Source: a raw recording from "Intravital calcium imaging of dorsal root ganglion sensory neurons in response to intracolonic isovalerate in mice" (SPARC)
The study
The authors image sensory neurons in the intact L6 dorsal root ganglion of isoflurane-anaesthetised male and female mice while isovalerate (200 µM) is delivered into the colon through a rectal catheter. A separate group gets alosetron, a 5-HT3 receptor antagonist, 10 minutes beforehand, to test for serotonergic signalling.

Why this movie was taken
It is one raw recording of many, from the isovalerate enema group (no alosetron), and was not chosen for what it shows. The ganglion was exposed by laminectomy and the spine held in a stereotactic frame under a confocal microscope. Grey is GCaMP6s, a calcium sensor expressed in NaV1.8 neurons (brighter when calcium rises). There are 391 frames, about 1 per second, from 0 to about 396 s; 1.66 µm per pixel, so the field is about 850 µm wide. The images are lightly smoothed, with gamma 0.7 and one contrast for the whole movie, so brightness cannot be compared between movies. Movement is not corrected. The enema time, and whether this file covers baseline, enema or a later step, are not recorded.

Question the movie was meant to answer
Does calcium activity in these sensory neurons change with intracolonic isovalerate, and if so in which cells and when?

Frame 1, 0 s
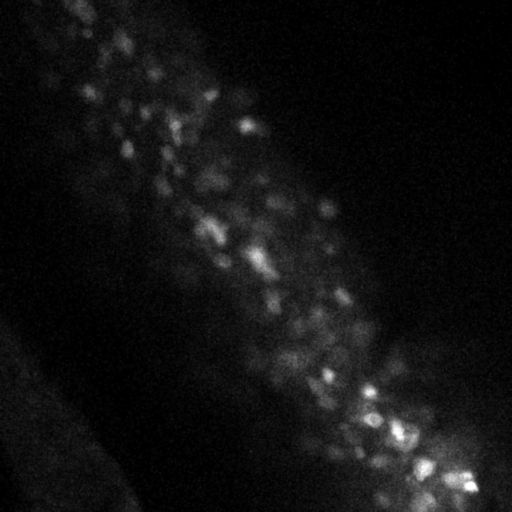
The L6 dorsal root ganglion holds the cell bodies of sensory neurons whose axons split, one branch running to the periphery and the other to the spinal cord. Only a minority of these neurons supply the colon, through the pelvic nerve; most serve skin, muscle or other organs. GCaMP6s is confined to NaV1.8 neurons, largely nociceptors. When spikes from the periphery invade the soma, voltage-gated calcium channels open and the sensor brightens within about a second, then fades over several seconds. In other work, isovalerate, a bacterial fatty acid, excites enterochromaffin cells through Olfr558, and their serotonin opens 5-HT3 receptors on nearby afferent endings. The experiment asks whether that gut signal reaches these somata.

In this frame, dozens of labelled neurons lie in a band along the ganglion, most about 20–35 µm across, as expected for small and medium NaV1.8 cells. A few show a bright cytoplasmic rim around a darker nucleus, the pattern of a sensor kept out of the nucleus and of a reasonably intact cell. The brightest neurons cluster toward one end, but a single frame cannot separate high calcium from strong expression, or from lying nearer the focal plane. Which cells are firing is still unknown, as is whether isovalerate has been given.

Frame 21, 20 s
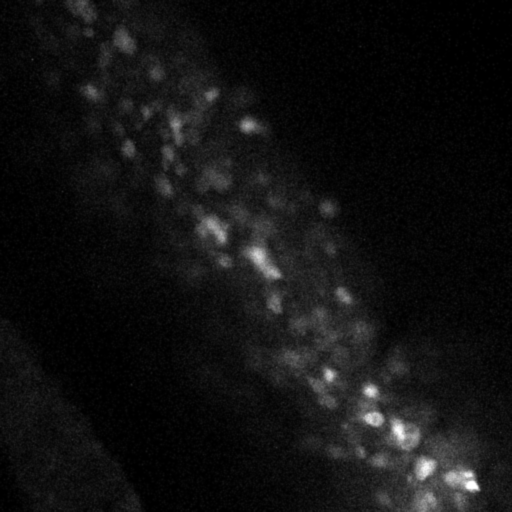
Several neurons fire brief, separate calcium transients from the start. One at the ganglion's outer edge, dim beside a brighter neighbour at first, peaks near 10 s, is fading at 13 s and is nearly back to its starting level by 20 s. A fast rise and a decay over several seconds fit a short burst of spikes invading the soma, followed by calcium clearance and slow GCaMP6s unbinding. The adjoining neuron does not follow it, which argues against movement or a shared input.

A dim neuron between the middle of the band and the brightest cluster is fading as recording begins, reaches a low by 10 s, then fires at about 13 s and is decaying again by 20 s. It was probably already active before the recording. In a bright touching pair near the middle, the lower cell makes a small rise near 5 s and begins a larger one at 20 s, while a ring-shaped neuron in the bright cluster brightens slowly from about 12 s.

Most other labelled neurons, including most of that cluster, hold steady, so their brightness probably reflects expression or resting calcium more than ongoing bursts. Scattered transients like these could be spontaneous firing or any peripheral input; nothing here ties them to the colon.

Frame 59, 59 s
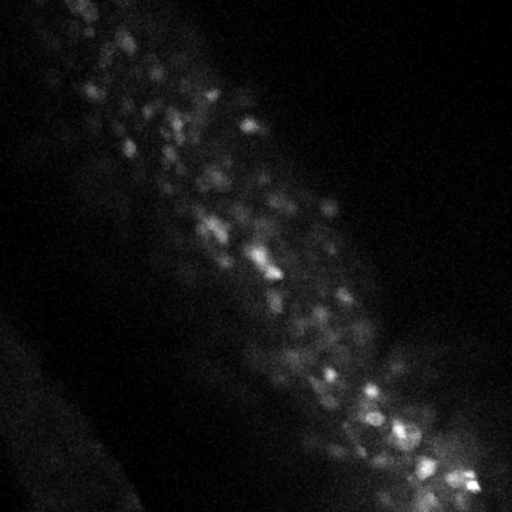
A few scattered neurons fire repeatedly, while most of the ganglion stays level. The lower neuron of the bright pair completes a burst from about 21 to 34 s, has dimmed by 40 s, stays low through 53 s, then fires again from 56 s and is bright at 59 s, while its touching partner hardly changes. Calcium clears fully between the two bouts, so this cell is intermittently active. The dim neuron toward the brightest cluster fires near 34 and 53 s. With its event at 13 s, that makes a spacing of about 20 s, which suggests a regular rhythm.

A previously almost invisible neuron beside the pair flashes at about 32–38 s, when the outer-edge neuron also fires and within a couple of seconds of the dim neuron's burst. One such coincidence among active cells may well be chance.

A ring-shaped neuron in the brightest cluster peaks near 30 s and then fades, and a neuron on the opposite side of the pair from that cluster falls nearly to background between about 33 and 50 s. Both may be clearing calcium after earlier firing, though focus could contribute.

No shared onset spreads across the population. Such sparse activity fits spontaneous firing or separate peripheral inputs, and without the enema time or gut labelling it cannot be assigned to isovalerate.

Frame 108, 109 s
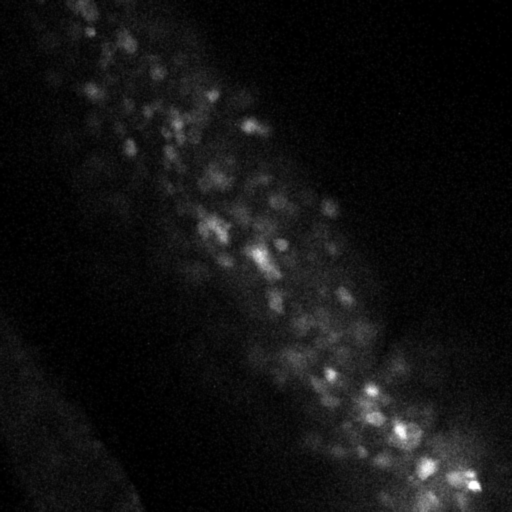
Several neurons fire repeatedly, and one keeps a regular rhythm. The dim neuron between the pair and the brightest cluster fires at about 74 and 96 s, extending a series with onsets 19–22 s apart. Each transient rises within 2–3 s and decays over about 10 s, so this soma probably receives a short burst of spikes on each cycle, from an intrinsic oscillation or a rhythmic peripheral input. In the bright pair, the lower cell has lost its calcium rise by about 70 s, fires for longer from 82 to 97 s and is back to baseline by 109 s, while its partner stays bright.

The almost invisible neuron beside the pair is dark at 101 s, begins to brighten at about 103 s and stands out as a compact round soma at 109 s, its second event after the flash near 35 s. A cell that is dark between events has low resting calcium or weak expression. The outer-edge neuron fires almost with it, peaking near 105 s and already decaying at 109 s. This is the second time these two have risen together, which makes a shared drive worth considering but does not establish one.

Most neurons remain level, so there is no population response, and the colon cannot be identified as the source.

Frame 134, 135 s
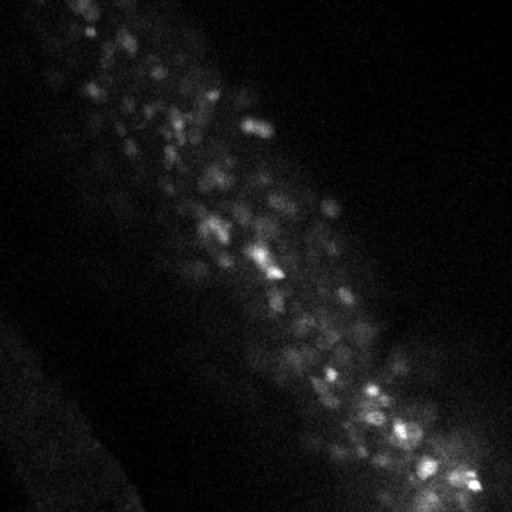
Several neurons keep firing, each on its own schedule. The cell beside the bright pair fades by 113 s and is lost in the background by about 120 s, so its second event was again a brief burst followed by calcium clearance. The lower cell of the pair starts rising at 121–122 s, is bright by 126 s and stays high through 135 s. Because GCaMP6s should fade within seconds, this plateau probably means spiking continues, in a longer bout than a single short burst.

Two adjoining neurons lie between the pair and the brightest cluster and fire separately. One brightens at about 110–113 s, while its rhythmic neighbour fires at 118–124 s, right on its cycle of about 21 s. The outer-edge neuron stays dim until about 128 s, then fires and nearly matches its steady neighbour at 135 s. In the brightest cluster, a small neuron beside a bright one rises steeply at about 131 s and is still high at 135 s. On the opposite edge of the ganglion, one neuron dims progressively from about 110 s, perhaps as calcium clears.

The staggered onsets argue against one synchronous drive, though a slow chemical stimulus could also recruit afferents at different times.

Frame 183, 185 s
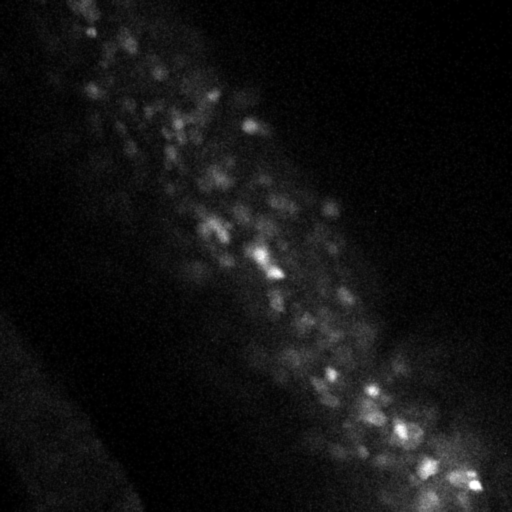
The same neurons go through further rounds of firing, while most of the ganglion stays level. The lower cell of the bright pair ends its bout of nearly 30 s at about 150 s, has cleared its calcium by 160 s, then climbs again at 176 s and is bright to 185 s. The outer-edge neuron peaks at about 141 s, drops by 151 s, fires again at 176 s and has faded by 185 s, so its bursts are shorter. The cell beside the pair fires three separate bursts, near 142, 157 and 175 s, rather than one lingering event. The rhythmic neuron toward the brightest cluster fires from 139 to 150 s and again at 167 s, so its bursts and intervals have become longer, and its adjoining neighbour is active from about 160 to 176 s.

The cell beside the pair and the outer-edge neuron start together, within about 3 s, near 140 and 176 s, as they did near 33 and 104 s. A common peripheral input, perhaps gut or bladder movement, could align these two, though the burst at 157 s had no outer-edge counterpart. The lower cell joins only at 176 s.

Slower changes occur elsewhere: the small neuron in the brightest cluster holds its high calcium until about 155 s and then partly fades, and a small soma at the ganglion's far end has about doubled in brightness since the first minute. These are scattered changes, not a new responding group.

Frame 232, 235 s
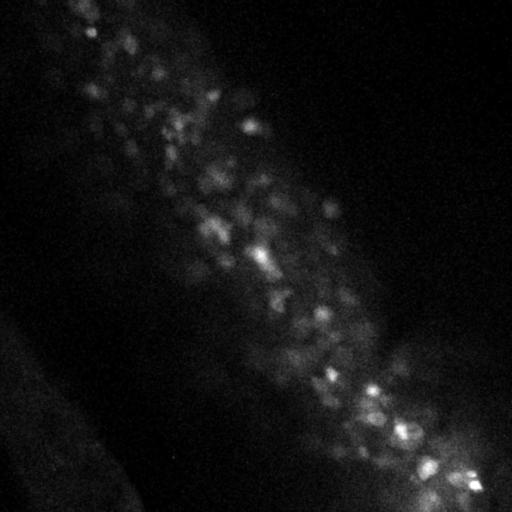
The rhythmic neuron toward the brightest cluster changes its firing mode. It fires at 192 s, has faded by about 210 s, skips its usual beat, then jumps at 224–225 s to a high plateau that is still flat at 235 s. Its earlier transients began to decay within a few seconds, or about 10 s at most, so continued brightness probably means it has moved from bursts to sustained spiking.

The lower cell of the bright pair stays high until about 198 s, then clears and is low from about 210 to 235 s. The cell beside it fires from about 185 to 196 s and is gone by 201 s. As these stop, two previously quiet neurons begin. One further along the band, away from the brightest cluster, fires repeatedly from 195 to about 217 s. A small neuron just below the pair switches on abruptly at 201 s and gives about five bursts up to 235 s, several seconds apart, so it is firing in clusters rather than at a slow steady rate. The small neuron in the brightest cluster also rises again at about 194 s.

This is the most concentrated turnover of active cells so far, and a chemical or mechanical change in an organ could produce it. However, some cells stop as others start, the onsets spread over about 30 s, and most neurons remain level, so it is not a clear response to isovalerate.

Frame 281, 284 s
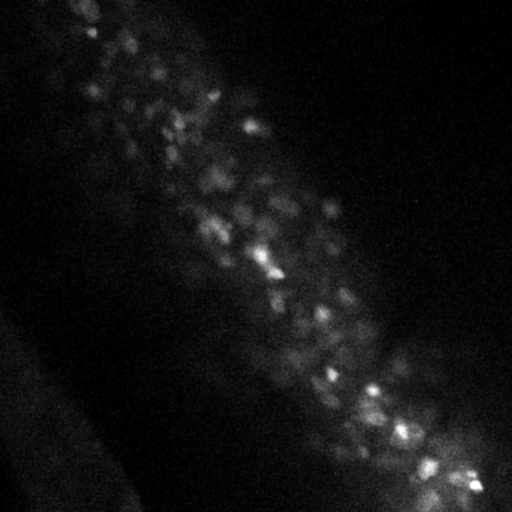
Two neurons now hold calcium high together. The rhythmic neuron toward the brightest cluster stays on the plateau it reached at 225 s, with no return to its earlier cycle of about 20 s. The lower cell of the bright pair enters its longest bout so far, rising at 237 s and still high at 284 s. GCaMP6s would have decayed over such intervals, so both somata are probably still receiving spikes. Their plateaus start about 12 s apart, which does not suggest one sudden trigger.

The outer-edge neuron fires a cluster of bursts from 236 to about 257 s, with a dip near 247 s, and is back near baseline by 260 s, followed by a small event near 280 s. Its start coincides with the lower cell's at 237 s, as it did at 176 s. Since the outer-edge neuron fires often, some such matches are expected by chance.

A neuron between the rhythmic cell and the ganglion margin, steadily bright until now, is dim at 235 s, recovers by 243 s, dips at 250 s and is bright again by 257 s. That pattern suggests a tonically active cell with brief pauses, seen while the adjoining neurons hold their focus. The small neuron in the brightest cluster fades after about 250 s. Most others stay level, so sustained firing in two cells is not by itself evidence of an isovalerate response.

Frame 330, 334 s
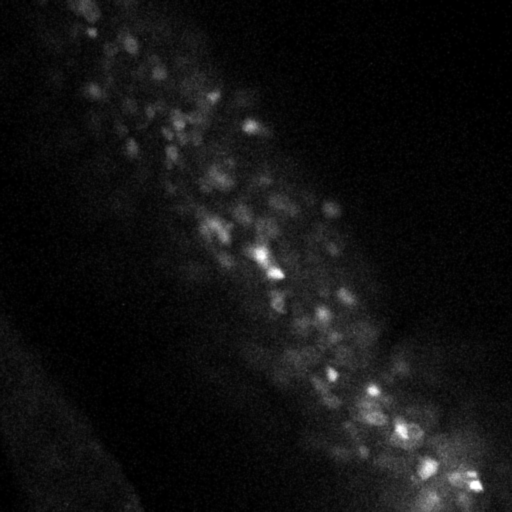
The lower cell of the bright pair finally ends its long bout and, after a rest, starts another. It begins to fade at about 288 s, after roughly 50 s of raised calcium, is dim from 301 to 318 s, then climbs at 325 s and is bright again by 334 s, while its partner changes little. Calcium is thus still being cleared promptly, so the long plateau probably reflected continued spiking rather than calcium overload or damage.

The rhythmic neuron toward the brightest cluster stays on its plateau, but from about 305 s shallow oscillations appear on it, about 5–6 s apart. Adjoining neurons do not share them, so movement is an unlikely cause; the cell has probably slipped from near-continuous spiking into rapid, closely spaced bursts, too fast for calcium to clear between them.

The outer-edge neuron fires near 290 s and from about 312 to 320 s, and is dim again by 334 s. Its first burst comes as the lower cell's calcium falls, and its second begins about 12 s before the lower cell's rise. These offsets weaken the idea of a shared input to the two. A neuron on the opposite edge, dim since about 140 s, slowly regains brightness from 300 s. No wider recruitment accompanies this firing, and it still cannot be tied to isovalerate.

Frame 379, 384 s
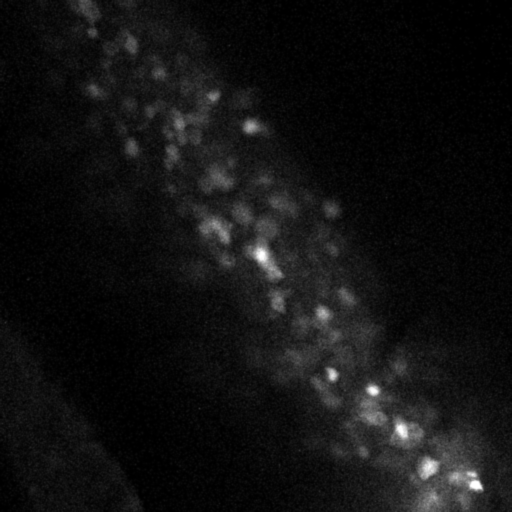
The lower cell of the bright pair completes another firing bout and then stutters. It stays bright through 350 s, falls from about 355 s and is clearly weaker by 359 s, but it rises again, less strongly, from 362 to 370 s before dimming by 376 s; its touching partner shows no matching change. The main bout lasted about 30 s, shorter than the one before. The weak second rise, starting before calcium had fully cleared, suggests a brief return of spiking rather than a clean rest.

The outer-edge neuron fires two strong bursts, near 362 and 371 s. The first begins within a few seconds of the lower cell's weak rise, while the second has no counterpart there. The neuron adjoining the rhythmic cell also fires again from about 371 to 381 s. The rhythmic cell itself remains high, still oscillating every 5–6 s until about 375 s.

The lower cell's main bouts, starting near 56, 82, 121, 176, 237 and 325 s, had been growing further apart, which could reflect a slowing peripheral rhythm or drifting excitability under anaesthesia, but the extra rise at 362 s breaks that trend. A small neuron at the end of the ganglion farthest from the brightest cluster is dimmer at 384 s than at 334 s, perhaps as calcium clears. Most other neurons stay level, and without the enema time isovalerate can be neither credited nor excluded.

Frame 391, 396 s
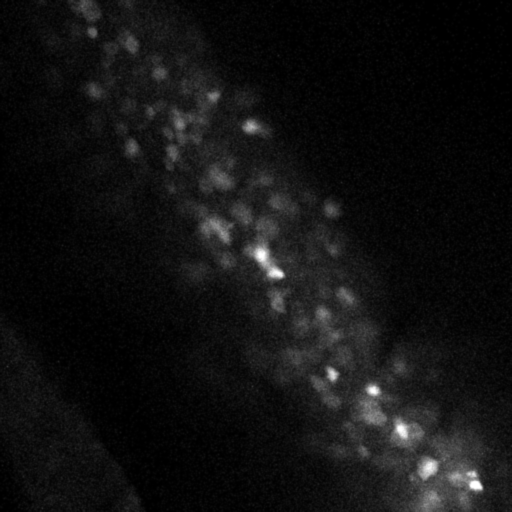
The lower cell of the bright pair fires once more as the recording ends. It is still dim at 384 s, begins rising at about 388–390 s and is bright from 392 to 396 s, while its touching partner barely changes. It responds quickly after less than 20 s of relative quiet since its weak rise near 365 s, so repeated calcium loading has not visibly impaired it. This strong bout starts about 65 s after the one at 325 s, against roughly 88 s before that, with the weak rise in between, so the rhythm is irregular.

The outer-edge neuron gains modestly around 387 s, just ahead of the lower cell, and is at baseline again by 396 s. This is another near-coincidence, but the outer-edge neuron fires so often that it adds little support for a shared drive. The formerly rhythmic neuron toward the brightest cluster, high for about 165 s, begins to lose calcium after about 392 s, possibly as its sustained firing eases; the recording stops before this is clear.

Most other neurons stay level. The movie shows a few NaV1.8 neurons firing in recurring bouts, one of which changed from regular bursts to sustained activity, without broad recruitment. Lacking the enema time and colon labelling, it cannot show whether isovalerate caused or altered them.

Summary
L6 ganglion somata report peripheral firing indirectly: spikes invading the cell body open calcium channels, GCaMP6s brightens, and the signal fades as calcium is cleared. Here about a dozen NaV1.8 neurons changed calcium clearly while most stayed level. The lower cell of the central bright pair fired from about 21, 56, 82, 121, 176, 237, 325 and 390 s, with a weaker rise at 362 s. Its bouts lasted from about 6 s to 50 s (237–288 s), mostly with a clear return to low calcium between them; its partner only brightened slowly. The intermittent neuron toward the brightest cluster fired every 19–22 s from 13 to 139 s, less regularly at 167 and 192 s, then jumped at 225 s to a plateau that lasted almost to the end, with 5–6 s oscillations from about 305 s. The outer-edge neuron fired brief bursts throughout, apart from pauses of up to about a minute. A nearly invisible neuron beside the pair fired near 35, 105, 142, 157, 175 and 185–196 s, then stayed silent. Two others fired only around 195–250 s. Most of the brightest cluster changed little, though a small neuron within it was high from about 131 to 155 s and 195 to 250 s, and a ring-shaped one faded after 30 s.

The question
This movie does not answer the question. Individual neurons clearly change calcium over time, but activity begins in the first seconds and recurs to the end, with no shared onset, broad recruitment or step in the number of rises. The closest thing to a change of state is a turnover at about 195–225 s, when one neuron fell silent, two quiet ones began and the rhythmic one switched to sustained firing. Those onsets spread over 30 s. Such activity needs no isovalerate: about 10% of L4 neurons were judged spontaneously active in anaesthetised control mice (PMC11017743), and another isovalerate movie and an alosetron movie of this dataset also show sparse, repeated firing. The enema time is unknown, no cell is identified as colonic (colorectal neurons are under 10% of L6 somata, PMC6513768), and this file may be baseline. An effect in a few colonic afferents therefore cannot be credited or excluded. Time-stamped baseline and vehicle recordings of the same cells would be needed.

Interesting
1. One neuron changes from regular bursts about 21 s apart to a plateau of about 165 s. The switch is certain, the cause is not: it could be a rhythmic peripheral input becoming continuous, or an intrinsic change in excitability. Recording colonic and bladder pressure during imaging, then blocking the pelvic nerve, would separate these, for this cell and for the lower cell's long bouts.

2. Up to 200 s, the nearly invisible cell beside the pair starts within 3 s of the outer-edge neuron in five of its six bursts, where about 1.6 would be expected by chance. They may share a peripheral drive, but events are few and this was one of several pairs compared, so confidence is low. The lower cell and the outer-edge neuron match no more often than chance. Longer recordings, with retrograde colon and bladder labelling, would test it.

3. At the end farthest from the brightest cluster, neurons drift in opposite directions. One is bright until about 110 s, low from 140 to 300 s and partly recovered by 396 s; a small soma rises several-fold to a peak near 230–250 s, then falls; others simply fade. Opposite courses argue against uniform bleaching, and suggest slow changes in firing or calcium, but local focus drift remains possible. Z-stacks with a calcium-insensitive reference fluorophore would distinguish these.

